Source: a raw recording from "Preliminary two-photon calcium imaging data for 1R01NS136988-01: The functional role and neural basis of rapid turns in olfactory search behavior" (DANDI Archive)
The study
The authors ask how mechanosensation helps a flying fruit fly estimate its own rotation during rapid turns (saccades). GLNO neurons relay self-motion information through the paired noduli of the central complex to the EPG compass neurons, which track heading. Left and right GLNO neurons were imaged in tethered flying Drosophila during mechanical or visual stimulation simulating rotation at different speeds.

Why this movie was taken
It is one of many recordings, here a mechanosensory session in a 3-day-old female (sub-01; UAS-GCaMP7f; UAS-tdTomato x R76E11-Gal4). Left panel: GCaMP7f, brighter with calcium. Right panel: tdTomato, an activity-independent reference, same field. File labels appear swapped, so channels were assigned from their dynamics. The two noduli lie one above the other; which is the fly's left is not stated, and the picture may be rotated or mirrored. The clip is 59.69 s from the middle of a longer recording; each of 157 frames averages 6 raw frames (about 0.38 s apart), background-subtracted and smoothed. Contrast is fixed within each panel but differs between them. Motion and bleaching are uncorrected. Stimulus times, wing movements and scale are not given.

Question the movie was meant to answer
Does GLNO calcium in each nodulus change during mechanosensory stimulation in flight, and how do the two sides compare over time?

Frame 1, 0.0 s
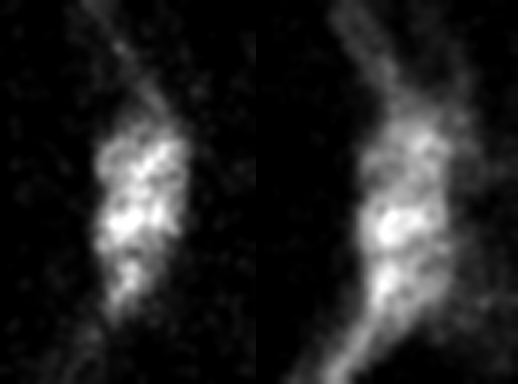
GLNO neurons carry self-motion signals from the lateral brain, where other work places their inputs in the gall and the lateral edge of the lateral accessory lobe, into the nodulus of their own side (PMC6283239). In connectome studies their nodulus terminals contact PEN neurons, which shift the EPG heading bump (PMC9477501), so a left-right difference in GLNO activity could tell the compass which way, and how fast, the fly is turning. The experiment asks whether mechanical stimulation simulating rotation drives that signal in flight. GCaMP7f reports calcium in the terminals, a slow proxy for their firing, while tdTomato shows how much neurite is present.

Both noduli already contain strong calcium-dependent signal: it is densest in a band near the junction between the two, and it fills the upper nodulus and the core of the lower one. The outer flank of the lower nodulus and the entering axon bundle are well filled with tdTomato but weak in GCaMP, perhaps because axons carry less calcium signal than terminals, or because reporter expression is uneven. The patchiness partly reflects packed terminals, since tdTomato is patchy too. The border between the noduli is not sharp, so no bias toward one side can be claimed until it is clear which one the band belongs to. One frame cannot separate resting calcium from an ongoing response, so this is only a reference for later changes.

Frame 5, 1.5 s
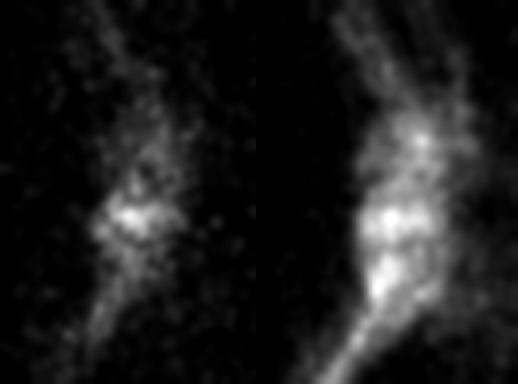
GLNO terminals in both noduli lost calcium over this 1.5 s, so the first frame probably caught part of a response rather than a resting level. tdTomato barely changes, so loss of neurite from the imaging plane explains little of it. A fall within about a second fits reduced firing followed by calcium extrusion and GCaMP7f's own decay.

The decline was not uniform. The junction band and the lower nodulus dimmed first, by 0.8 s, while the outer upper nodulus stayed comparatively bright. By 1.5 s the upper nodulus was faint and the junction band had partly recovered, reversing the balance. Such opposite timing suggests the two regions are driven separately, perhaps by GLNO neurons from opposite sides. The band dimmed together with the lower nodulus, so it may belong to that side. A changing turn signal could produce this, but without stimulus or wing records the cause is open, and the recovery, though seen at both 1.1 and 1.5 s, is confined to the band.

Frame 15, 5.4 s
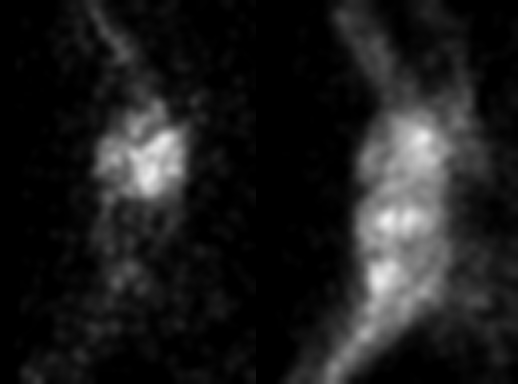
The two GLNO populations take turns: calcium rises in the lower nodulus, then activity switches to the upper one. By 2.3 s the junction band and the terminals below it brightened together, and they stayed high through 3.4 s while the upper nodulus stayed faint. By 4.2 s the lower nodulus had collapsed and the upper one had risen, and the upper terminals kept strengthening to 5.4 s. This supports assigning the band to the lower nodulus.

The axons fit this: the lower bundle carries faint calcium during the lower phase, and a thin upper neurite is clearest during the upper phase. tdTomato shifts slightly the same way and at the same moment, as a little GCaMP light leaking into the tdTomato channel would produce, but far too little to explain the swap.

Such push-pull suits a rotation signal whose direction reverses. In walking flies, calcium in the PEN neurons that GLNO contacts flip-flops between the noduli as the fly turns one way and then the other (PMC5440168). Oppositely tuned inputs or mutual inhibition could produce it, and without stimulus times neither sensory nor self-generated turning can be assigned.

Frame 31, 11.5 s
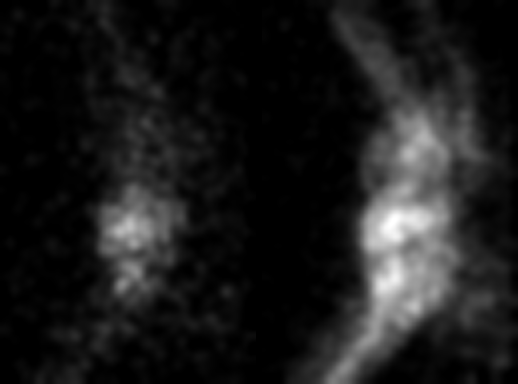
The GLNO populations trade places again, but first the upper one stays ahead for more than five seconds in two separate pulses. Its terminals peaked near 5.7 s, lost calcium unevenly and had fallen close to their quiet level by 8.0 to 8.8 s; a second, weaker pulse peaked at 9.6 s, with the thin upper neurite faintly visible. By 9.9 to 10.3 s both noduli were weak and nearly balanced, and by 11.5 s the lower nodulus, junction band included, dominated while the upper one was close to background.

The gap is informative: the upper terminals quietened without a rise below and then fired again, so loss of activity on one side does not by itself release the other, and one side can respond twice running. That weakens mutual inhibition as the sole explanation and favours separate, oppositely tuned drives, whose strength could vary with turn speed as well as direction. No regular rhythm is evident yet.

tdTomato brightened modestly in the band from 6.5 s, while GCaMP there was still faint, so that shift probably reflects slight movement and cannot account for the switch.

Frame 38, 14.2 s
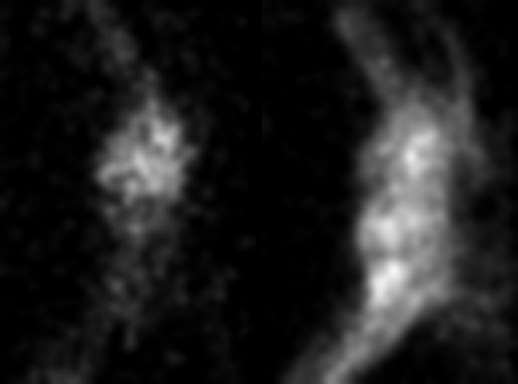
The GLNO populations swap again, and this time the lower nodulus holds the lead only briefly. Its terminals peaked at 11.9 s, dropped sharply by 12.2 s and were weak by 13.0 s. The upper terminals stayed faint until about 13.4 s, then climbed quickly and dominated by 14.2 s. The lower burst lasted only about one second at half its height, much shorter than the preceding two-pulse upper phase.

The pause with both sides weak matches the handover near 10.3 s. Because falling GCaMP7f lags falling firing, the lower neurons probably quietened earlier still, yet the upper ones did not rise at once. This again argues against simple release from inhibition and fits a drive passing through a low-rotation state before reversing, though noise and slow indicator kinetics blur the timing.

Calcium in the upper neurite follows the thicker upper tdTomato bundle, so it is probably that nodulus's input axons. The slight tdTomato shift toward the upper nodulus is far smaller than the swap.

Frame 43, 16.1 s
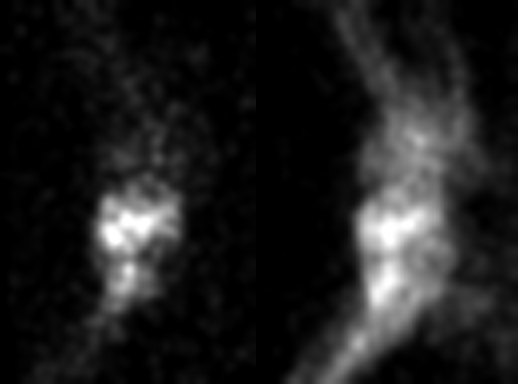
The GLNO populations reverse again: the upper one starts to fade soon after its peak, and the lower one fires up strongly. Upper terminals had already lost calcium by 14.5 s and kept fading through 15.3 s, when both noduli were weak. The junction band and the terminals below it began rising at 15.7 s and surged by 16.1 s, with faint calcium in the lower axon bundle.

This is a third handover through a weak state, again consistent with a turn drive falling before it reverses. The abrupt lower rise suggests a burst of firing. The upper decline took more than a second, slower than the fall of the lower terminals after 11.9 s, so upper firing probably wound down gradually rather than stopping at once. Switches are now closer together than during the long upper phase, so the drive is irregular in duration.

Band and core terminals rise together, supporting their shared origin, but one tdTomato-filled flank of the lower nodulus stays dim, perhaps because it holds entering axons or less active neurites. tdTomato in the band rises together with the surge, as expected if a little GCaMP light leaks into that channel; the change is far too small to explain it.

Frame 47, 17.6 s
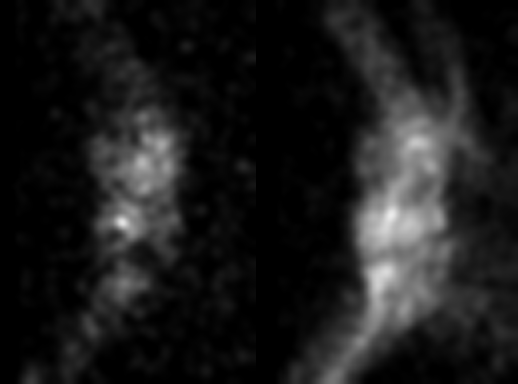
Both GLNO populations are now active together, so this handover is an overlap rather than a clean swap. Upper terminals gained calcium by 16.5 s, with faint signal in their input axons, while the lower nodulus and its band stayed bright through 16.8 s. The upper side then eased slightly. The lower terminals declined by 17.2 s and more sharply by 17.6 s, leaving the two nearly balanced at moderate levels, apart from one bright spot in the band.

The last three reversals passed through a weak state, so that is not obligatory. Co-activation argues against strict mutual exclusion and suggests that a shared drive, perhaps general mechanosensory or flight-related input, can add to an opposed turn signal. Two quick turns in opposite directions, blurred by GCaMP7f decay, could look similar, though the lower side was still high when the upper rose.

tdTomato also dims at 17.6 s, in the band and in the calcium-poor flank alike, so movement probably exaggerates the final lower drop, but it shows too little upper change to explain that nodulus's rise.

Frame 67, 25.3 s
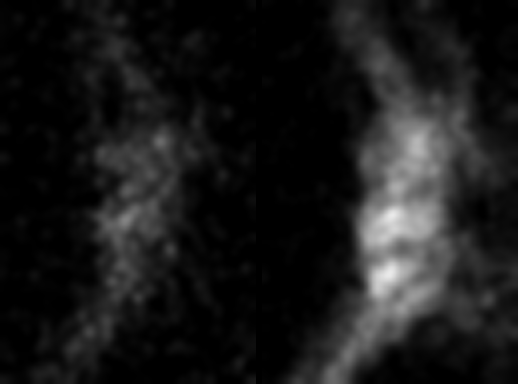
The GLNO populations pass through further joint activity and several quick exchanges, each smaller than the last big lower burst, and then fall quiet. At 18.0 to 18.4 s both noduli rose together, the lower one close to its strongest level. By 19.9 to 20.3 s the upper terminals clearly led, with calcium in their input axons. By 21.4 s the lower nodulus, its band especially, had surged to one of its strongest responses while the upper had dimmed but not emptied. The lower burst collapsed by 22.2 s as the upper briefly regained the lead; a moderate upper pulse at 23.7 s and a moderate lower one at 24.5 s followed. By 25.3 s both noduli are weak and nearly balanced.

tdTomato remains strong, so the quiet reflects less calcium rather than lost tissue or bleaching. Low activity on both sides again argues that neither side is simply released when the other stops. The shrinking alternating pulses suggest that the turn drive weakened, whether from a stimulus pause, little turning, or a flight change.

The joint rise at 18.0 s again suggests that a shared drive can add to the opposed one. Within the 21.4 s surge, one lower flank again stayed dimmer.

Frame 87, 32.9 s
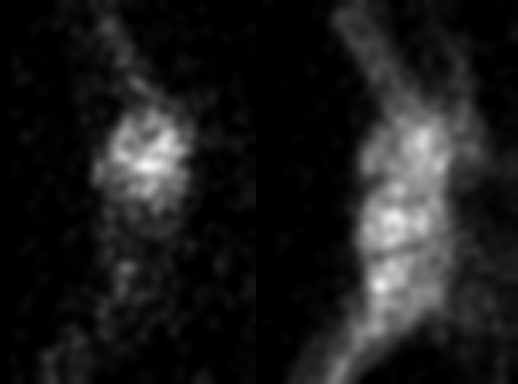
The quiet breaks into two separate lower-nodulus responses, and then the lead passes to the upper GLNO population. Both noduli first sank almost to background at 26.4 s, so the faint signal at 25.3 s was partly residual activity or decaying GCaMP7f rather than baseline. The lower terminals rose moderately by 27.9 s, faded by 29.1 s, and rose much more strongly by 30.2 s. By 31.8 s both sides were weak, and by 32.9 s the upper terminals were strongly active, with calcium in their input axons.

Two lower responses with no strong upper one seen between them argue against obligatory alternation, as from a simple oscillator. Their unequal strength suggests graded drive, perhaps encoding rotation speed. Upper signal was lower at 30.2 s than at 29.1 s, which fits oppositely signed input or some inhibition across sides.

Each burst fills its own territory, with the two meeting near the junction, confirming that the band belongs to the lower nodulus. tdTomato shifts only modestly, so movement cannot explain the exchange.

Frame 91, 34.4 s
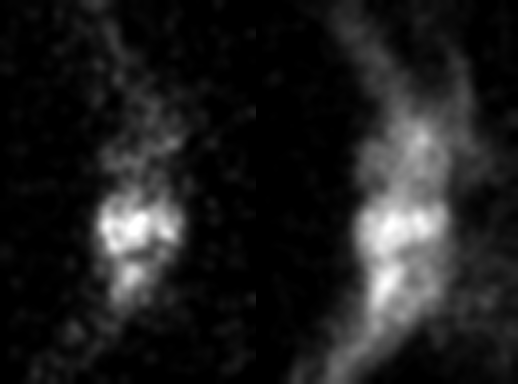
The lower GLNO population takes over in an abrupt burst after the upper one has been winding down for about a second. Upper terminals lost calcium from 33.3 s but were still moderately active at 34.1 s, when only faint signal had appeared in the junction band. By 34.4 s the band and the lower core had surged within about one averaged frame, while the upper nodulus had dropped further. The asymmetry fits a sudden rise in lower firing against a gradual loss of upper firing, with calcium clearance and GCaMP7f decay adding some lag.

Upper activity began falling before any clear lower rise, so the lower burst cannot have started that decline, though inhibition could have hastened its end. A turn drive that weakened, then reversed sharply, explains both steps. This handover skipped the doubly weak state, perhaps because upper calcium had not yet cleared.

The lower flank again stays dim despite containing tdTomato. tdTomato also brightens in the band with the surge, but only by the small amount expected from GCaMP light leaking into its channel, so there is no sign that movement contributed.

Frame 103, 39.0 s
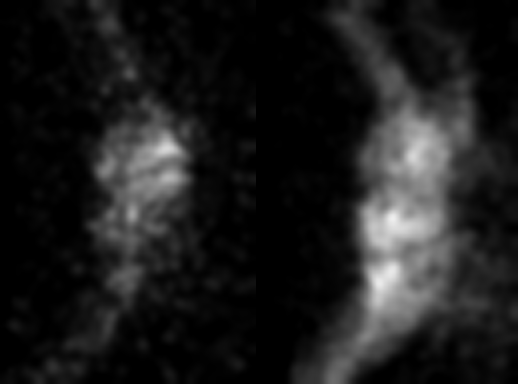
The two GLNO populations move from opposed signalling to shared activity and then snap back to push-pull. The lower burst eased by 35.2 s without an upper rise. From 35.6 s upper terminals, and faintly their input axons, gained calcium while the lower ones stayed strong. Both noduli dipped near 36.5 s and then peaked together at 37.1 s, each close to its own maximum, before easing to similar moderate levels at 37.5 s.

This overlap lasts about two seconds, longer than the one near 17 s, and its joint peak strengthens the case for a shared drive added to the turn signal. Leftover GCaMP7f signal from one switch could not rise again with the other side, although rapid back-and-forth turning could still look like co-activation.

By 37.9 to 38.3 s the lower nodulus, band and core together, had surged as the upper dimmed; by 39.0 s the upper led and the lower had mostly faded. Two opposite shifts within about 1.5 s suggest a quickly reversing drive. tdTomato brightness follows the same swings only as far as leaking GCaMP light would make it, so movement explains none of them that can be seen.

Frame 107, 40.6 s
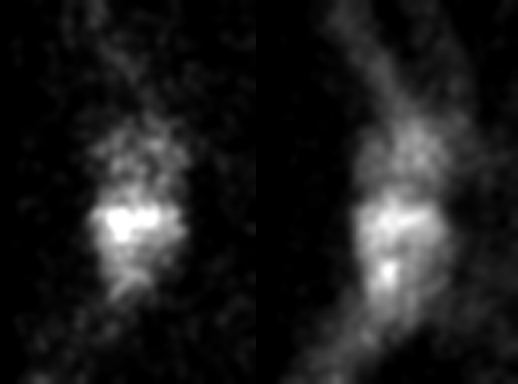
The upper GLNO population holds its lead for roughly another second, then the lower one fires up abruptly. Upper terminals stayed moderately active through 40.2 s, with faint calcium in their input axons, while lower calcium drained to near background by 39.8 s. Lower terminals had begun a modest rise by 40.2 s, before the upper side had clearly declined. By 40.6 s the junction band had surged and the upper nodulus had dimmed without emptying.

Unlike at 34.4 s, no upper wind-down came first, so a gradually weakening turn drive fits less well here. A sharp reversal is more likely, perhaps with brief shared drive or cross-inhibition, which 0.38 s averages cannot separate. The surge is strongest in the band, with the core and its outer flank weaker, again suggesting uneven recruitment.

tdTomato dims above and in both axon bundles while the band stays bright, so slight movement probably exaggerates the upper fall but explains little of the surge.

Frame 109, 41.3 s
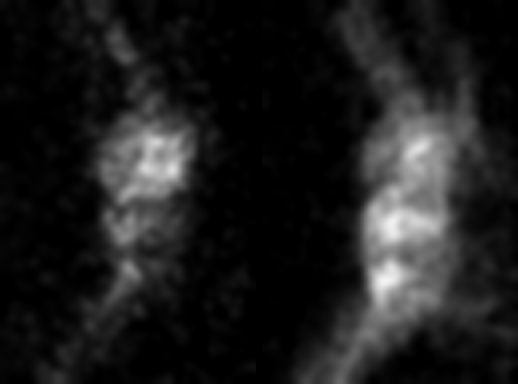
The lower GLNO burst proves very brief, and the upper population regains the lead within about 0.7 s. By 40.9 s calcium in the junction band had fallen steeply while upper terminals rose only slightly, leaving the sides nearly balanced. By 41.3 s the upper terminals led, with calcium in their input axons, and the band and core had faded further. So steep a lower fall suggests firing stopped soon after the surge, leaving mainly calcium clearance and GCaMP7f decay.

Because the upper side never emptied, the lower burst looks like a short interruption of upper signalling. A brief opposite turn, perhaps saccade-like, would fit, but without wing or stimulus records that is a guess.

The lower axon bundle stays visible in GCaMP as its terminals dim. Axonal calcium may clear more slowly, but tdTomato also sharpens there and brightens in the upper nodulus, so movement probably contributes, though too little to explain the reversal.

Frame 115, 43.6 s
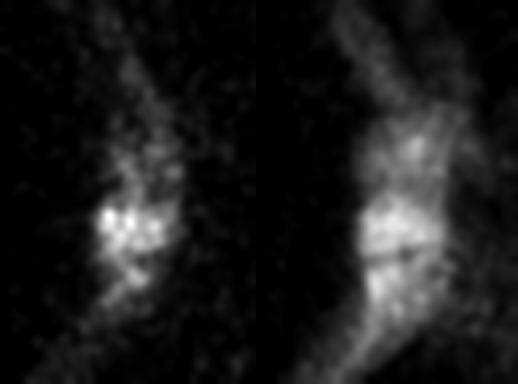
The upper GLNO population falls quiet, fires again, then yields abruptly to the lower one. Upper calcium dropped by 41.7 s as the lower terminals made a modest pulse, leaving the noduli balanced. A slight lower bias at 42.1 s faded into a doubly weak state at 42.5 s. The upper terminals surged by 42.9 s and held through 43.2 s, and by 43.6 s the junction band dominated, with calcium in the lower core and its axons.

The lower pulse at 41.7 s is about as large as the first of the paired lower responses near 28 s, so this sequence could still be an alternation with a weak opposite turn in the middle. It does not count as the upper side firing twice without a lower response. A turn drive that reversed weakly, lapsed, then swung strongly one way and the other would fit.

The upper signal halves within one averaged frame, so GCaMP7f and calcium clearance can be that fast, and the slower upper declines before 16 and 34 s probably reflected firing winding down. tdTomato dims in the upper nodulus at 43.6 s only as much as the loss of leaking GCaMP light predicts, so movement need not have contributed to this swap.

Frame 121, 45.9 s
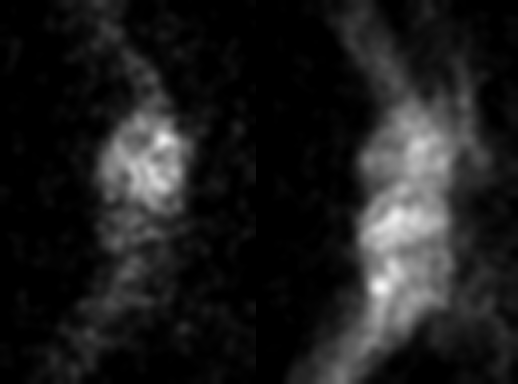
The lower GLNO population holds its lead for about a second, winds down, and then the upper one fires up abruptly. Lower calcium peaked near 44.0 s, as the upper terminals emptied almost to background, and eased through 44.8 s. The upper terminals then surged by 45.2 s while the lower ones were still moderately active. By 45.9 s the upper nodulus dominated, with calcium in its input axons, and the lower band and core had faded.

This is the 34.4 s handover with the sides exchanged, so either population can wind down before its partner jumps. A turn drive that weakens and then reverses sharply fits both. The overlap at 45.2 to 45.5 s need not mean shared drive, because lower calcium kept falling and may be mostly residual, though inhibition from the newly active side could have hastened its loss.

tdTomato stays strong in the band and lower core as their GCaMP fades, so movement explains little of the lower decline; the slight tdTomato brightening above is no more than leaking GCaMP light predicts.

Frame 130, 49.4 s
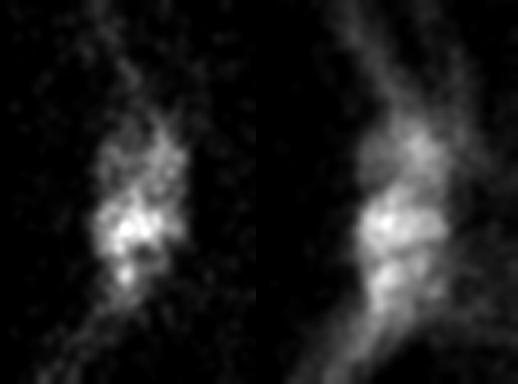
Both GLNO populations fall silent and then fire up together, the clearest co-activation so far. The upper terminals lost calcium through 46.7 s, and both noduli were weak and nearly balanced at 47.1 and 47.4 s. By 48.2 s both had risen strongly, with calcium in the upper input axons, and both stayed high at 49.0 s. The upper side then fell to a moderate level by 49.4 s, leaving the lower band and core in the lead.

Because this rise starts from a doubly weak state, neither side's signal can be leftover calcium from an earlier turn. That strengthens the case for a shared drive, perhaps flight-related or general mechanosensory input, with a turn signal then added on top. Very fast alternating turns that GCaMP7f blurs together remain possible.

The late upper drop while the lower side stays high fits a returning opposed signal or cross-inhibition. tdTomato is dimmer at 47.4 s and brighter by 48.2 s, so movement probably exaggerates the joint rise but accounts for little of it.

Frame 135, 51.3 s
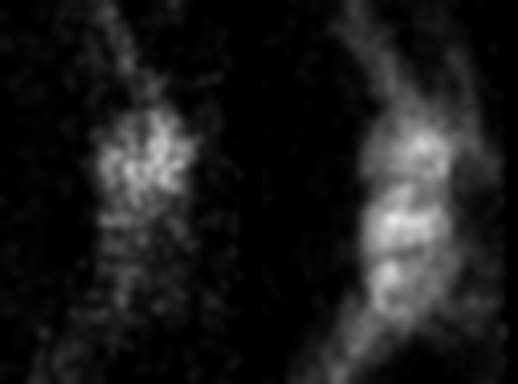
The two GLNO populations return from joint activity to push-pull, and the lead then passes from the lower to the upper nodulus. Upper terminals kept losing calcium until they were faint at 50.1 s, while the junction band and lower core stayed strongly active. Because only one side fell, simple loss of the shared drive cannot explain this; an opposed turn signal or cross-inhibition probably held the lower side up or pushed the upper one down.

By 50.5 s the lower terminals were easing as the upper ones began a slight recovery. By 50.9 s the upper nodulus led, and by 51.3 s the lower was weak while upper input axons carried clear calcium. The two changes overlap within the frame averaging, so neither can be said to cause the other; a drive reversing over about a second fits.

tdTomato stays strong in the band and lower core throughout their calcium loss, so movement explains little of it, though modest tdTomato brightening in the upper nodulus may exaggerate that side's rise.

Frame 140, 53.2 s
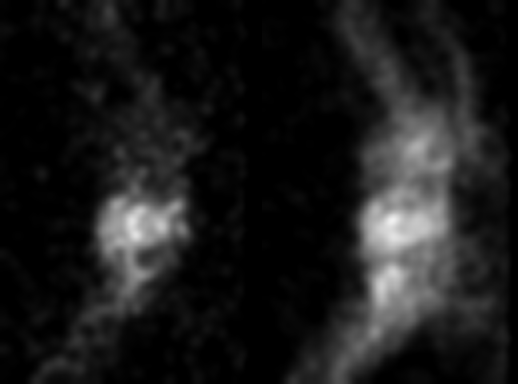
The lower GLNO population takes over abruptly, sags, then fires up again as the upper side drains. Upper terminals and their input axons were still active at 51.7 s, with only a slight lower rise. By 52.0 s the junction band and lower core had surged and upper calcium had dropped to a moderate level. The lower signal eased through 52.8 s, then strengthened again by 53.2 s, with calcium in its axon bundle and the upper nodulus nearly empty.

As at 40.6 s, no clear upper wind-down came first, which suits a sharp reversal of the turn drive. The lower sag brought no upper rebound, again arguing against simple release from inhibition; two pulses of same-direction drive are more likely. Upper calcium took about a second to clear after its initial drop, slower than near 43.6 s, so some upper firing probably persisted.

tdTomato changes little between 52.8 and 53.2 s, so the second lower rise is largely calcium. The outer flank stays dim again.

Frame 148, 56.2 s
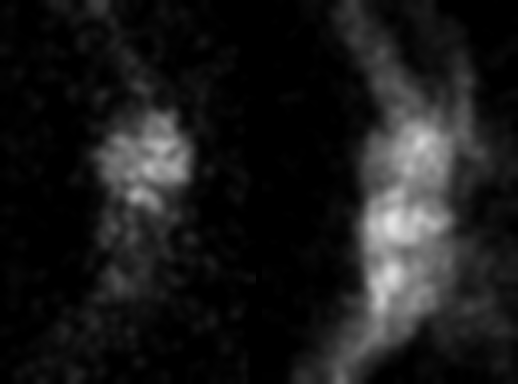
The lower GLNO population gives one more pulse and shuts off, and after a silence of about a second the upper one fires abruptly. Lower calcium dipped at 53.6 s, returned strongly by 53.9 s in the band, core and axon bundle, then fell steeply by 54.7 s. This third lower pulse since 52.0 s, with the upper nodulus still faint at each dip, supports repeated same-direction drive, either stimulus pulses or successive turns.

Both noduli stayed weak from 55.1 to 55.9 s, so the upper surge at 56.2 s, which comes before its input axons clearly brighten, is hard to explain as rebound from lower inhibition. A turn drive that stopped, then restarted in the opposite direction, fits better.

A small patch at the junction lit up with the upper nodulus while the rest of the band stayed dim, so the band's upper edge may include some upper terminals, though this rests on one frame. tdTomato persists through the silence; its slight upper brightening at the surge matches the leak of GCaMP light and does not suggest movement.

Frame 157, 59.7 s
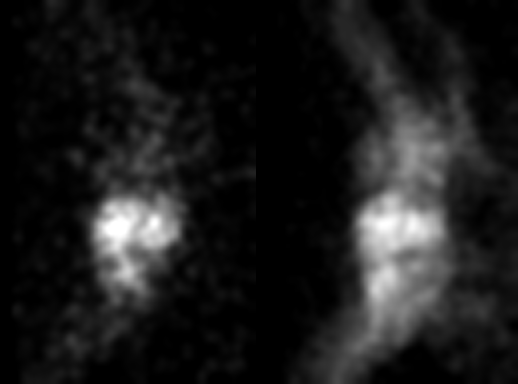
The upper GLNO population holds its lead for about two and a half seconds, winds down, and then the lower one fires one of its strongest bursts. Upper terminals stayed strongly active through 58.2 s and eased by 58.9 s, while their input axons still carried clear calcium. Lower terminals remained near background apart from a slight, passing rise at 58.5 s. By 59.7 s the band and lower core had surged, with faint calcium in their axons, and the upper nodulus was nearly empty.

As at 34.4 s, the upper decline began before any sustained lower rise, which suits a turn drive that weakens and then reverses sharply. The small junction patch was no longer separate from the upper nodulus by 56.6 s, which is compatible with an upper origin. tdTomato dims above and brightens in the band by about what leaking GCaMP light predicts, so movement explains little of the swap.

Across the clip, the fast changes on the two sides are opposed, but their levels only weakly so, because joint activity and joint silence are common and irregularly timed. Without stimulus times, mechanosensory drive remains unproven.

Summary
GLNO neurons carry self-motion signals into the nodulus of their own side (PMC6283239). In connectome studies they contact PEN neurons there, which shift the EPG heading signal (PMC9477501), so a left-right calcium difference could report turn direction and speed. Here both populations start active (0.0 s), then often trade places. The lower nodulus, including most or all of the junction band, leads near 3.4, 11.9, 16.1, 21.4, 30.2, 34.4, 44.0, 53.2 and 59.7 s. The upper one leads near 5.7, 14.2, 20.3, 32.9, 39.4, 45.9, 51.3 and 56.6-58.2 s, often with calcium in its input axons. Leads last from under a second to more than five, with no clear rhythm. Some handovers pass through a doubly weak state (10.3, 13.0, 55.1-55.9 s), while others are abrupt (40.6, 43.6 s). Both sides are co-active near 16.5, 18.4, 35.6-37.5 (joint peak 37.1) and 47.8-49.0 s. A turn drive that varies in strength and reverses irregularly, with a shared drive sometimes added, probably explains this. tdTomato shifts too little to account for the swaps, and mostly follows calcium as leaking GCaMP light would.

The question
The movie answers this partly. GLNO calcium clearly changes in each nodulus, several-fold from quiet to burst. The two sides often oppose each other: the lower dominates at 16.1 and 59.7 s, the upper at 45.9 s, and frame-to-frame changes on the two sides run in opposite directions (correlation about -0.4). The opposition of their levels is weak over the whole minute (about -0.2). One side alone is above half its range in about 54% of frames, both in 15% (as at 0.0 and 48.2 s) and neither in 31% (as at 26.4 s). In four other flies of this dataset, two with mechanosensory and two with visual stimulation, the level correlation is -0.5 to -0.8 and both sides are high together in only 1-2% of frames, so this fly's frequent overlap is unusual. Whether mechanosensory stimulation drives these changes cannot be determined, because stimulus and wing records are missing; self-generated turns or internal activity remain possible. The fly's left and right are also unassigned. Movement is small and affects only a few moments (for example 17.6 and 47.4 s); 0.38 s averages plus GCaMP7f decay limit claims about which side changes first.

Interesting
1. Both populations sometimes rise together, once from near silence (47.4 to 48.2 s) and once to a joint peak (37.1 s). A shared flight or mechanosensory drive may add to the turn signal. Confidence is moderate: fast alternating turns could blur together, and the four other flies hardly show it. Faster imaging with wing tracking would separate these.

2. One side's silence does not reliably release the other (8.4, 55.1-55.9 s), and either side can respond twice running (upper at 5.7 and 9.6 s, lower at 27.9 and 30.2 s). This argues against a simple alternating oscillator or rebound; separate, oppositely tuned inputs are more likely. In walking flies PEN calcium flip-flops between the noduli with turns (PMC5440168), as such inputs would require. Confidence is fairly high for the pattern, low for the circuit. Silencing GLNO on one side while imaging the other would test cross-inhibition.

3. One flank of the lower nodulus contains tdTomato but stays dim during strong bursts (16.1, 59.7 s), as the entering axon bundle does. It may hold entering GLNO axons rather than terminals, or other R76E11 cells. Confidence is low, because reporter expression may differ. Single-cell labelling would distinguish these.

